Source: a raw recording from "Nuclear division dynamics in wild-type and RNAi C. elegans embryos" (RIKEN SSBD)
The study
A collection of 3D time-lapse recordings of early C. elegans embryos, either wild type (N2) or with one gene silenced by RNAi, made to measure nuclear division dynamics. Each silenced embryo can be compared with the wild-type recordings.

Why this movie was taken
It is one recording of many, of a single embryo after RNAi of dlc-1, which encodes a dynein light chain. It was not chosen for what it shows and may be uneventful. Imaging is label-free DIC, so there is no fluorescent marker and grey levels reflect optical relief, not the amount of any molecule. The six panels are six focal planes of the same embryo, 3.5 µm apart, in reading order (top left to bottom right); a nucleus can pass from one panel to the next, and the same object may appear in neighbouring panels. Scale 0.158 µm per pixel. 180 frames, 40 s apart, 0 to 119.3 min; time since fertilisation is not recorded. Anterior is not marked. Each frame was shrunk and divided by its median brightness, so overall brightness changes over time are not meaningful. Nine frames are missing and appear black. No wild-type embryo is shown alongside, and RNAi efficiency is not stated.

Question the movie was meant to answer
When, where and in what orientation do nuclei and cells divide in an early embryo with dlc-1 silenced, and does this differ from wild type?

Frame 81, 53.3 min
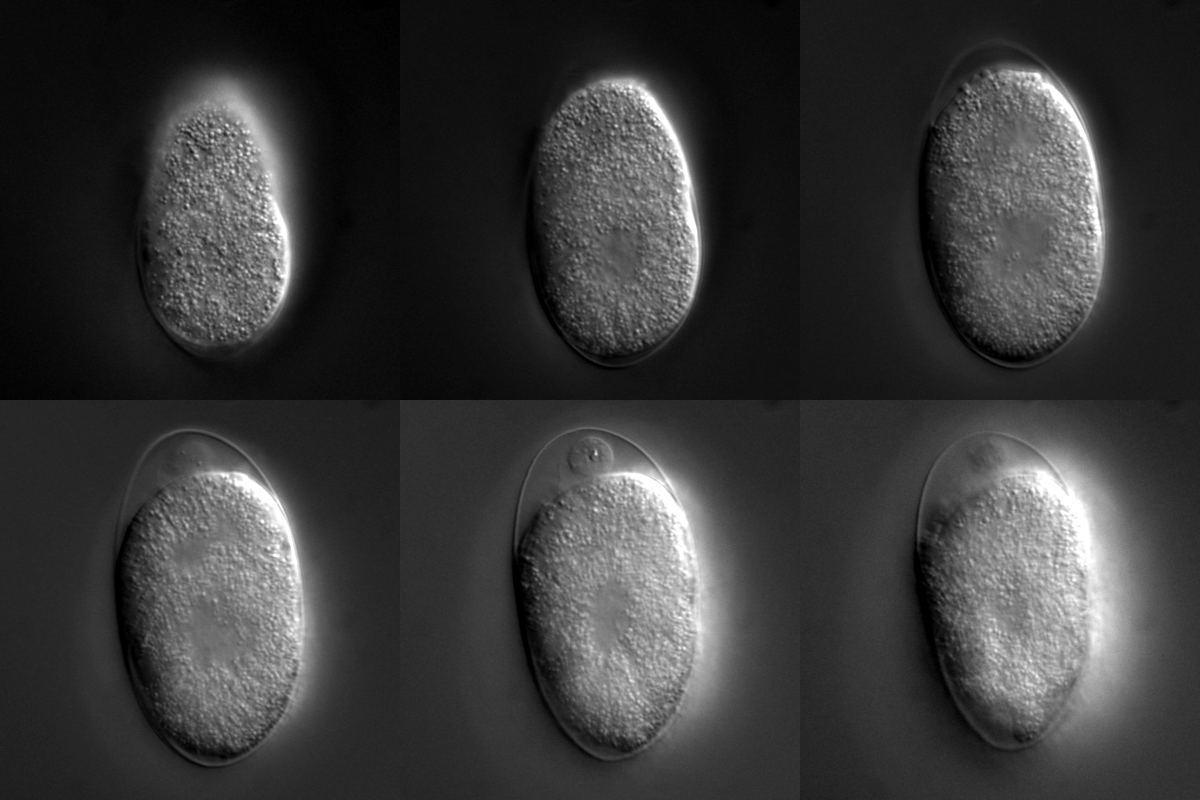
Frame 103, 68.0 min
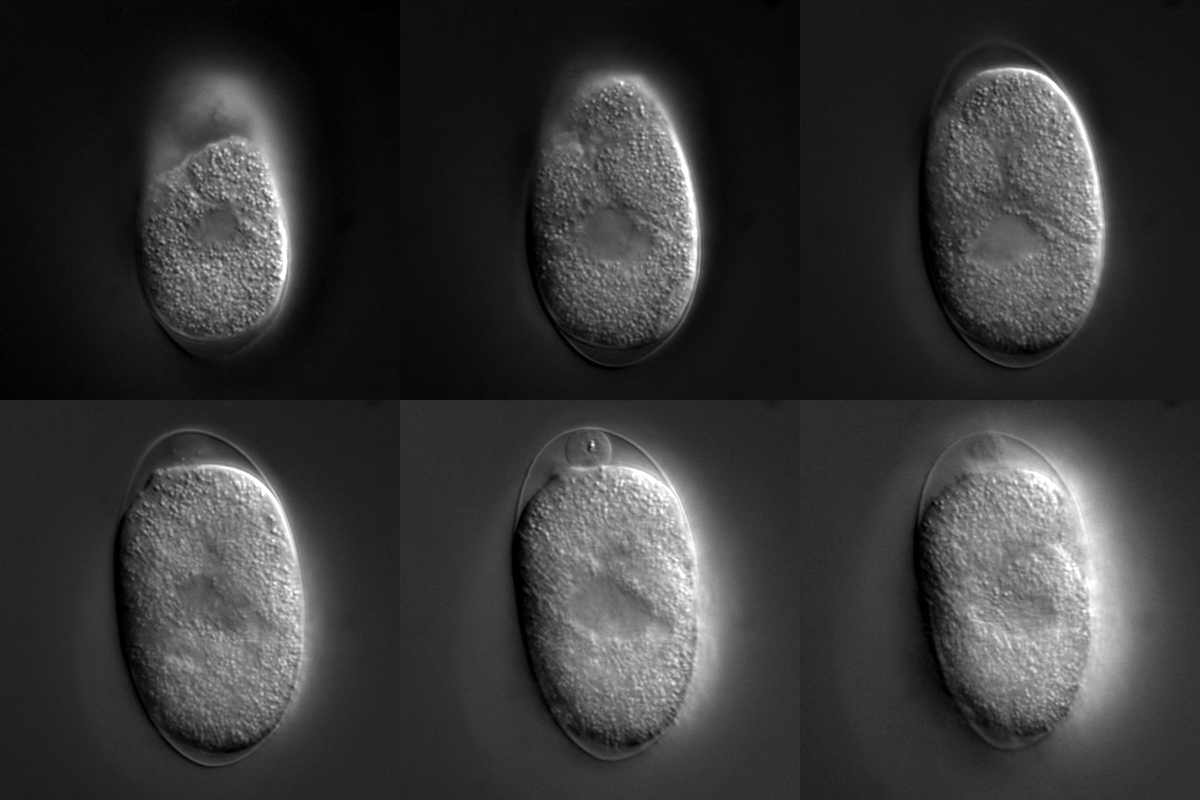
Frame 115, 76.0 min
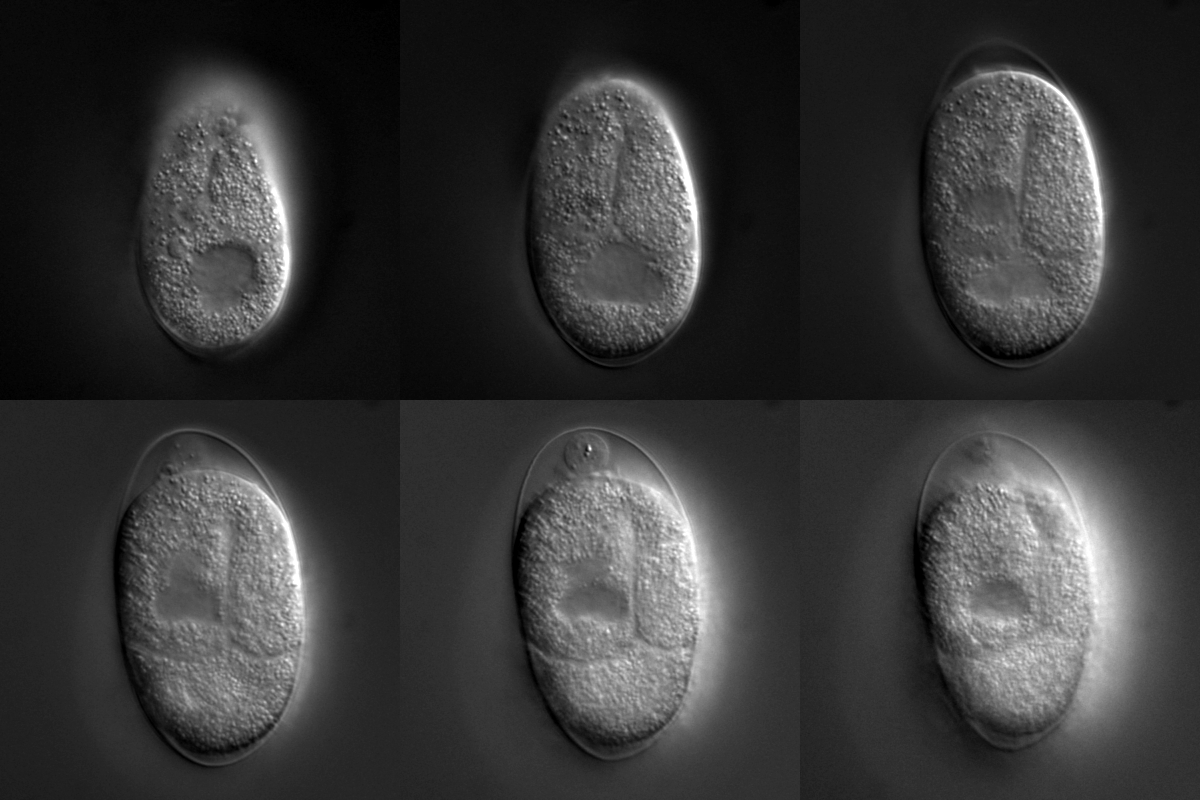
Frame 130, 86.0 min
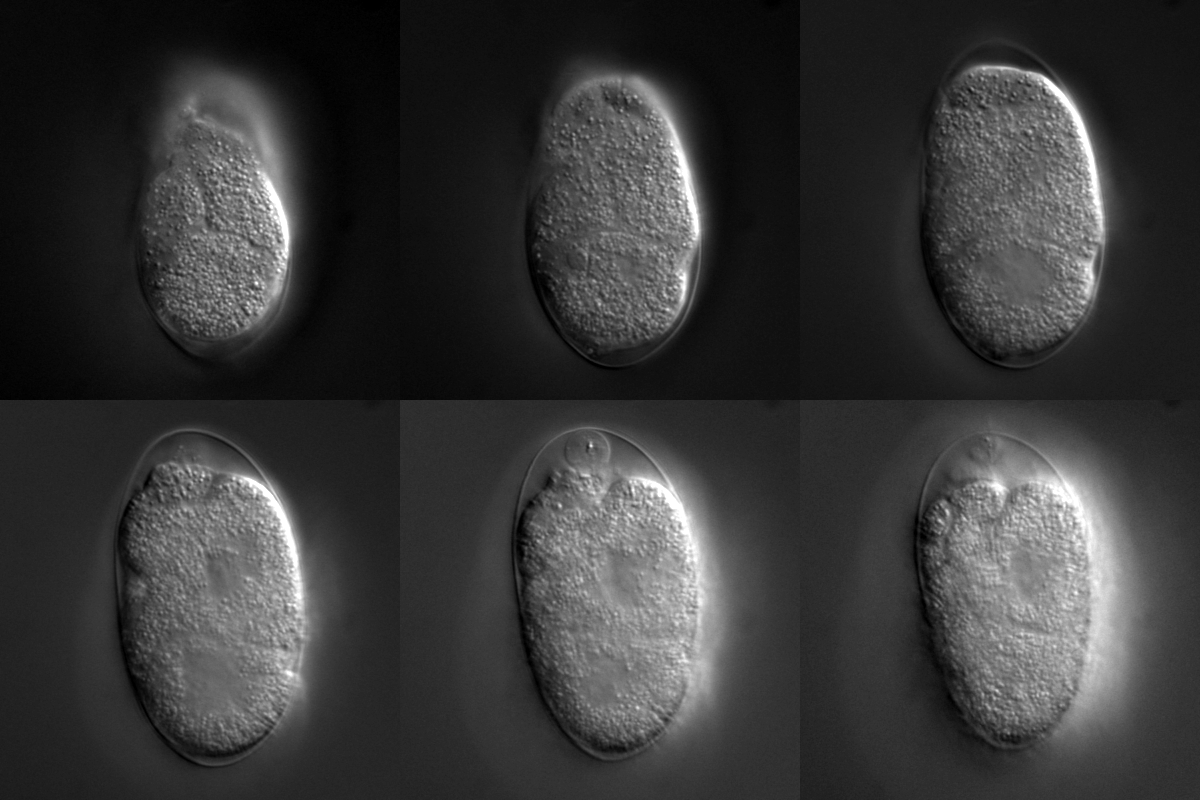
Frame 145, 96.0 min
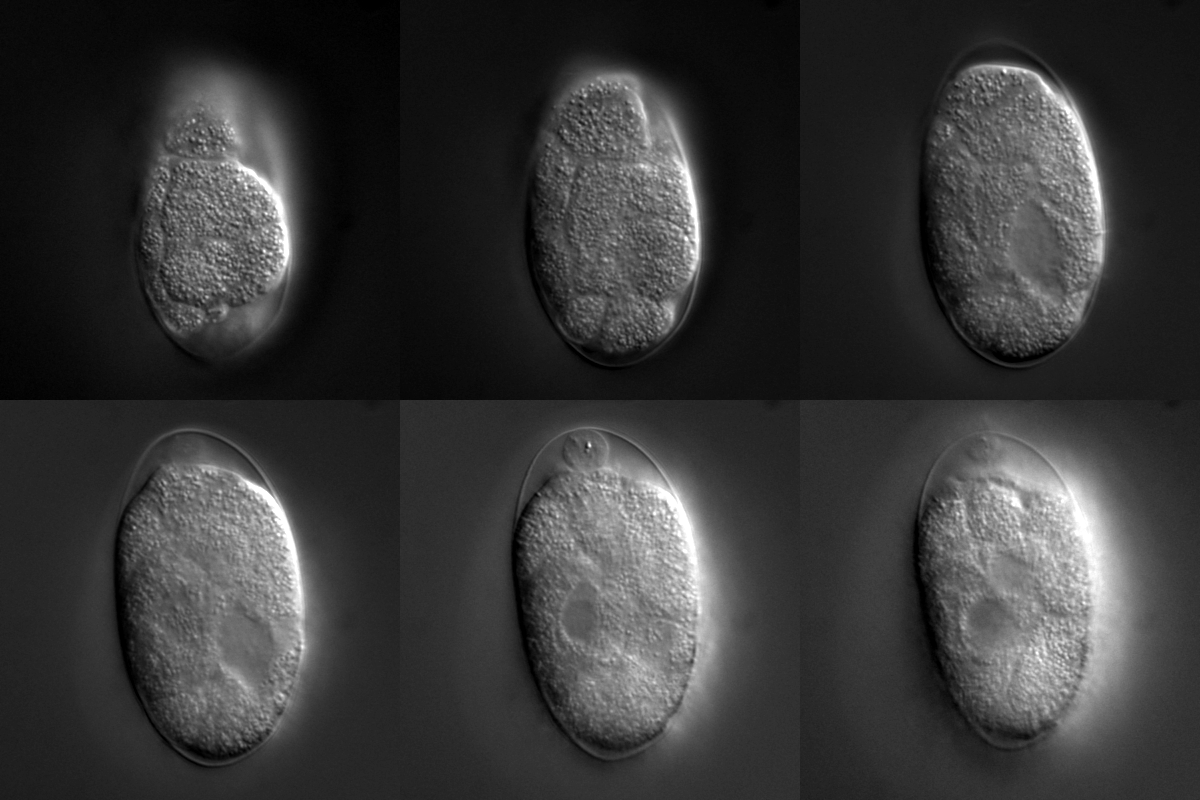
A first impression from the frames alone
Straight internal partitions sharpen during interphase and recede around the next mitotic entry. Seen: after the third round of furrows mostly relaxes (about 60 to 63 min), oblique, transverse and lengthwise boundaries become sharper from 63 to 76 min while the nuclei are bounded. The straight lengthwise one recedes from its anterior end at 77.3 to 79.3 min, as the nuclei become ragged, and is largely gone by 82.6 min. The second-cycle band behaved similarly: it straightened by 40.7 min and faded at about 44 min, just before the third breakdown. Established: cytokinetic ingression is normally driven in anaphase and telophase. Inference: these may be incompletely closed furrow membranes that adhere in interphase and are pulled open when the cell rounds for mitosis, or internal membrane sheets that are remodelled at mitotic entry. Neither was directly imaged. The transverse boundary survived, so opening is selective.

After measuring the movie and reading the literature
Incomplete cell boundaries form, then draw back
In one worm embryo treated to silence a dynein light chain, two of three internal boundaries followed through the movie vanished again, one around the time the nuclei broke down and one 4-5 minutes earlier, as expected if cell division often failed to finish.

When an animal cell divides, a furrow cuts inward and must seal. If it stays open, the halves can rejoin. This one dlc-1(RNAi) embryo looks like repeated failure to seal, but the tests that would prove it could not be run: there is no membrane marker, no fine z series and no second dlc-1 embryo.

Of three boundaries followed, two were lost and one outlasted its neighbour. The clearest is a lengthwise partition in the anterior half. In plane 5 its line score rises from background at 72.7 min to a peak at 76.7 min and falls to background by 80.0 min, far above both controls. Plane 3 is only marginally above control and plane 4 is not. The line shifts 2-4 um sideways in all three planes. Its upper end retreats about 10 um in plane 5, noisily; plane 4 shows no steady retreat. The transverse boundary lasts longer in deeper planes.

The proposed link to mitosis is weaker than stated. The second-cycle band is untraceable by 43.3 min, yet the nearby nucleus breaks down at about 47-48 min: 4-5 min later. The third-cycle loss starts at 77.3 min, about when the anterior nucleus looks ragged, but that staging is by eye and the plane-5 area measurement does not support a time for it. So 1 of 2 losses coincides with breakdown. The sharpening also has two phases: an open cleft from about 65-66 min, then the lengthwise line at about 73-75 min.

The best explanation is late furrow regression after incomplete cytokinesis (about 70%). The second-cycle band grows from an ingressing furrow, is not a complete wall in plane 5, and first-cycle furrows also relax. In 4 of 4 wild-type movies the first cell boundary is present before and after the next breakdown, though only in sampled frames of one plane.

Could the imaging create this? No projection or averaging was used, but six planes 3.5 um apart can lose a tilting sheet, and in one wild-type movie a closed boundary fades and returns within 80 s. Loss in planes 3 and 5 within about 2 min, without return in planes 2-6 by f124, makes this less likely, not impossible. Frame 111 is missing; no frames repeat.

The nearest paper opened, PMC7401816, reports late regression of deep furrows in cyk-4 embryos and of shallow ones when dynein and centralspindlin pathways both fail. What remains new is a description in one dlc-1 embryo. Cause, mechanism and any dlc-1 specificity are untested.

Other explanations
(1) Mitotic entry itself opens boundaries at a fixed time: 10%. For: 1 of 2 followed losses (cycle 3) starts about when the anterior nucleus looks ragged. Against: 1 of 2 (cycle 2) is complete 4-5 min before breakdown; the transverse boundary lasts longer.
(2) Focus, tilt or rotation hides a persisting boundary: 12%. For: 3.5 um spacing, sideways drift of the line, plane 4 peaking later, and the wild-type boundary that fades and returns. Against: planes 3 and 5 lose it within about 2 min of each other and it is not seen to reappear in planes 2-6 by f124.
(3) Internal ER sheets remodelled at mitosis: 5%. For: membrane type not imaged. Against: the cycle-2 band is continuous with a surface furrow.
(4) Complete boundary later lost by cell fusion: 3%. Not excluded.

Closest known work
NEAREST, OPENED: PMC7401816 (passages read). cyk-4 mutant one-cell C. elegans embryos fail by late regression of a furrow that had passed 50%; embryos defective in both centralspindlin and dynein pathways form shallow furrows that regress after a long delay. Same: C. elegans, late regression, a dynein link. Different: one-cell stage, dhc-1/lin-5 not dlc-1, no later-cycle partitions in the passages read. What is left as new: only the description, in one dlc-1(RNAi) embryo, of later-cycle partitions and their timing.
PMC6679584 (passages read): rab-5 RNAi leaves multinucleate cells (43/88 embryos); sec-6 RNAi gives regressing furrows in polar-body division. Different gene; timing against the next mitosis not found in the passages read.
PMC11536048 (passages read): cell-by-cell cytokinesis outcomes in 2- to 8-cell ts mutants; timing of regression not found there.
PMC9799973 (opened): no relevant passage returned.
PMC4359736 (abstract only): Drosophila syncytial furrows ingress and regress each cycle in normal development.
PMC9772925 (abstract only): dlc-1(RNAi) embryos, P granules.

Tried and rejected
Oriented-filter component length returned long components in frames with no visible line. Shortest-path length gave zero on the visible partition and non-zero in the control, because its control region included the cell edge; both rejected. The straight-line fit finds the visible line clearly in plane 5, marginally in plane 3 and not reliably in plane 4; fitted lengths are noisy and not used. Cycle-2 band loss and wild-type persistence were read by eye, not measured. Smooth-area nuclear staging gives clear drops in plane 2 but does not time the anterior cycle-3 nucleus. Literature searches found no description of this sequence in dlc-1 embryos.

